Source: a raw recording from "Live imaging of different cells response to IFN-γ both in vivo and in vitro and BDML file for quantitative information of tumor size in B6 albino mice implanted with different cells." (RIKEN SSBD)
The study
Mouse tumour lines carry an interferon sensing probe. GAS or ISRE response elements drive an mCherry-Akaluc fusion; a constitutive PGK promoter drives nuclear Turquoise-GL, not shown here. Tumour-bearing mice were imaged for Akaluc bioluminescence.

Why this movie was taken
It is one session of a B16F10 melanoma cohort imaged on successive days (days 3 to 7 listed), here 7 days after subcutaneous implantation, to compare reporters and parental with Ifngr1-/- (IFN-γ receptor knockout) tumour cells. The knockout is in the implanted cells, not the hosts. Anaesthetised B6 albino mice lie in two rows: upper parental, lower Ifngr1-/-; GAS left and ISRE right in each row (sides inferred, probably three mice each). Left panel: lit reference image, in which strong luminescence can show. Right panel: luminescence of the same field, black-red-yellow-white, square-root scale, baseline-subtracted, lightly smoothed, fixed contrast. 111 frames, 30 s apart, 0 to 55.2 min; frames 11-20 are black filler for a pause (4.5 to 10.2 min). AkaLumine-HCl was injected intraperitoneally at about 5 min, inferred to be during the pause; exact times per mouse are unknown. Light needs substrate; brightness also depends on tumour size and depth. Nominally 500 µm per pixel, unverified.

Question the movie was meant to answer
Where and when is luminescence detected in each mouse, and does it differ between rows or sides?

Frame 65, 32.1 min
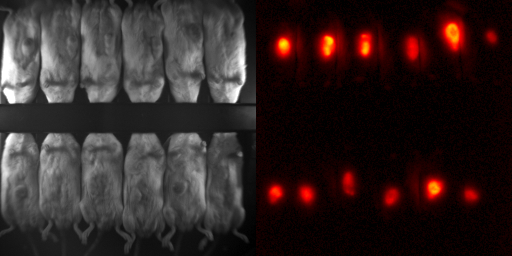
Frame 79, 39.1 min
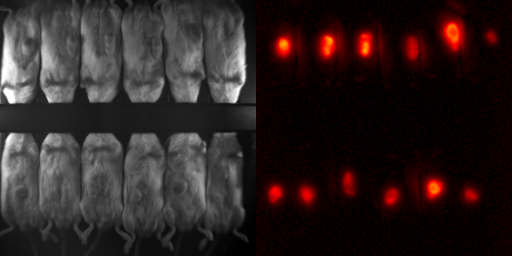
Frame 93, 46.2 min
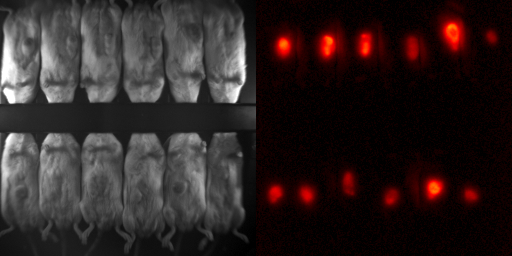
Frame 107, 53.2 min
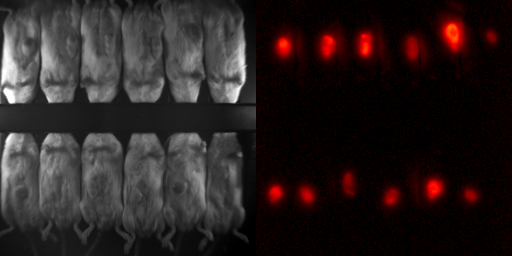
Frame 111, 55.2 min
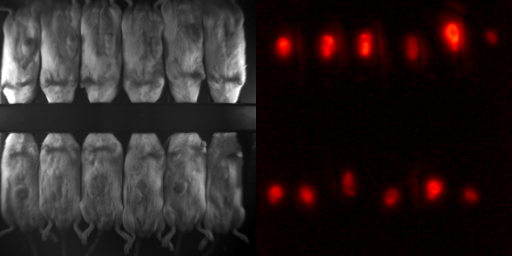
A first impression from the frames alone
At 44 min the third parental tumour is the brightest focus in the field, back near its level of about 18 min. Seen: at 44.2 min this tumour outshines the larger fifth parental tumour, although most other tumours have faded well below their early levels. By eye it is close to its own brightness at 17 to 18 min. Inference: this mouse still has enough enzyme and AkaLumine for near-early output, so its troughs, not its peaks, may be the abnormal state, with oxygen or flow throttling the reaction. Substrate spared during a trough could also give an overshoot on return. Fading is therefore not a pure readout of substrate clearance.

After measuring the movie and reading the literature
A fading tumour briefly doubles its light, twice
In one anaesthetised mouse out of twelve, on one day out of five, a melanoma's fading glow roughly doubled twice for several minutes, the second time slightly above its 18-minute level, and dipped after each surge; the cause was not measured.

What cannot be tested comes first: no flow, oxygen or breathing was recorded, so any cause is inferred, and the strong event belongs to one tumour of twelve, in one of 60 tumour-sessions.

In this session every tumour lights up after substrate and then fades. The third parental tumour (probably GAS) does not simply fade. After linearising the display, its light at 43.7-44.2 min is 83 units against 72 at 18.1 min, while the other eleven stand at 0.20-0.56 of their own 18 min values. It outshines all of them, by peak and integral, for six frames. The observation is confirmed but incomplete: a larger surge, 125 units, occurred at about 26 min.

The surges are real light. Box size, display exponent, background and baseline choice do not remove them; the tumour is not clipped; in-plane movement is about a tenth of a pixel or less; no other tumour follows; the separate lit image brightens at the same place and times. Both lift the whole tumour, most at one edge (gain maps r=0.88), though that edge does not rise first. A repeated tilt toward the camera is not fully excluded.

The interpretation holds in part. At 44 min enzyme and substrate sufficed for more light than at 18 min, so light at a given moment, in this tumour, is not a pure readout of substrate. Two steps fail or stay open. Substrate sparing needs a trough before each peak; in two of two surges the light beforehand was 0.92-1.00 of baseline and the deep minima, 0.58-0.72, came after. And the quiet light falls at 0.028 per min, within the range of the other tumours (0.024-0.055), so peaks and troughs are both simplest as departures from ordinary decay. A standing throttle relieved twice remains possible.

The best explanation, inferred, is a few minutes of extra blood supply to a supply-limited tumour. Melanoma xenografts have spontaneous oxygen fluctuations slower than 0.1 cycle per min, and luciferase light falls with hypoxia or vascular shutdown. Smaller humps appear in 0, 0, 2, 3 and 9 of twelve tumours on days 3 to 7, knockouts included, and variability is higher on day 7 than day 3 at all twelve positions. Growth could cause that; so could differences between sessions. The dip after a surge is not general: one of 18 smaller humps had one.

The probable source, PMC10511040, adopts one maximum per mouse, and I found no within-session curve in the passages read. That rule could score this mouse on its 26 min surge, 1.7 times its earlier maximum. This is a clear but single case of a known kind of physiology.

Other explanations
(a) First reader's version: peaks are the unthrottled state, troughs the abnormal one (about 20%). For: a line through the two peaks falls 0.023/min (inference), also a plausible decay. Against: T3 would be throttled most of the session although its quiet light decays like its neighbours'. No test here separates these. 
(b) Substrate spared in a trough causes an overshoot (about 5%). Against, in 2 of 2 surges: no deep trough before (0.92-1.00), deep minimum after (0.58-0.72); the return after the first minimum stops at about baseline. Brief exhaustion of oxygen or substrate after a surge, or a flow oscillation, fits the order but is untested. 
(c) Delayed or second wave of absorption (about 5%). Against: the falls of threefold or more in 2-3 min. 
(d) Posture, depth or optical change (about 8%). For: gain is uneven and identical in both surges, as a repeated tilt or skin shift would give; motion toward the camera cannot be measured. Against: in-plane registration about 0.1 px or less, no step. 
(e) Camera, scaling or frame artefact (<1%). 
(f) New reporter transcription (<1%).

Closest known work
Nearest opened: PMC2394245 (passages): human melanoma xenografts show spontaneous pO2 fluctuations below 0.1 cycle/min, attributed mainly to redistributed perfusion. Same: minutes scale, melanoma. Differs: oxygen probes, mostly regional, no light. Left as new: a spontaneous, whole-tumour, roughly twofold rise and fall in reporter light (one tumour, two events). 
PMC3723249 (opened, passages): imposed hypoxia reversibly lowers luciferase light, with a rapid rise on re-oxygenation; D-luciferin, no spontaneous surges in what I read. 
PMC4647875 (opened, passages): systemic and tumour-specific spontaneous oxygenation fluctuations in isoflurane-anaesthetised mice, by BOLD MRI. 
PMC3427339 (opened, passages): dynamic bioluminescence reads drug-induced vascular shutdown; control kinetics reproducible, no surges described. 
PMC10511040 (opened, passages): probable source; one maximum per mouse. 
PMC12221400 (search opening only, not opened): bioluminescent oxygen sensing of brain hypoxic pockets.

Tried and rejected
Could processing have made it? Box size, display exponent, background subtraction, baseline choice, clipping, duplicates and movement were tested and do not remove it. The movie is display-converted (8-bit, lightly smoothed); raw counts were unavailable, so exact ratios carry the assumed square-root scale. No temporal averaging or excerpting was applied to the main trace; only the detector smooths over 3 frames. 
Went against me: the post-surge dip does not generalise (1 of 18 other humps below 0.8); the blind baseline shrinks the first peak from 2.2x to 1.84x; the region of greatest gain does not lead in time, so my earlier wording 'leads' is withdrawn; growth of variability is not stepwise at T3 (0.04, 0.02, 0.05, 0.13, 0.29) and T3 ranks 3rd, 11th, 3rd, 1st, 1st; the late rise on day 6 is partly shared with other mice. 
Not readable: breathing, because lit-panel changes are common to all mice.

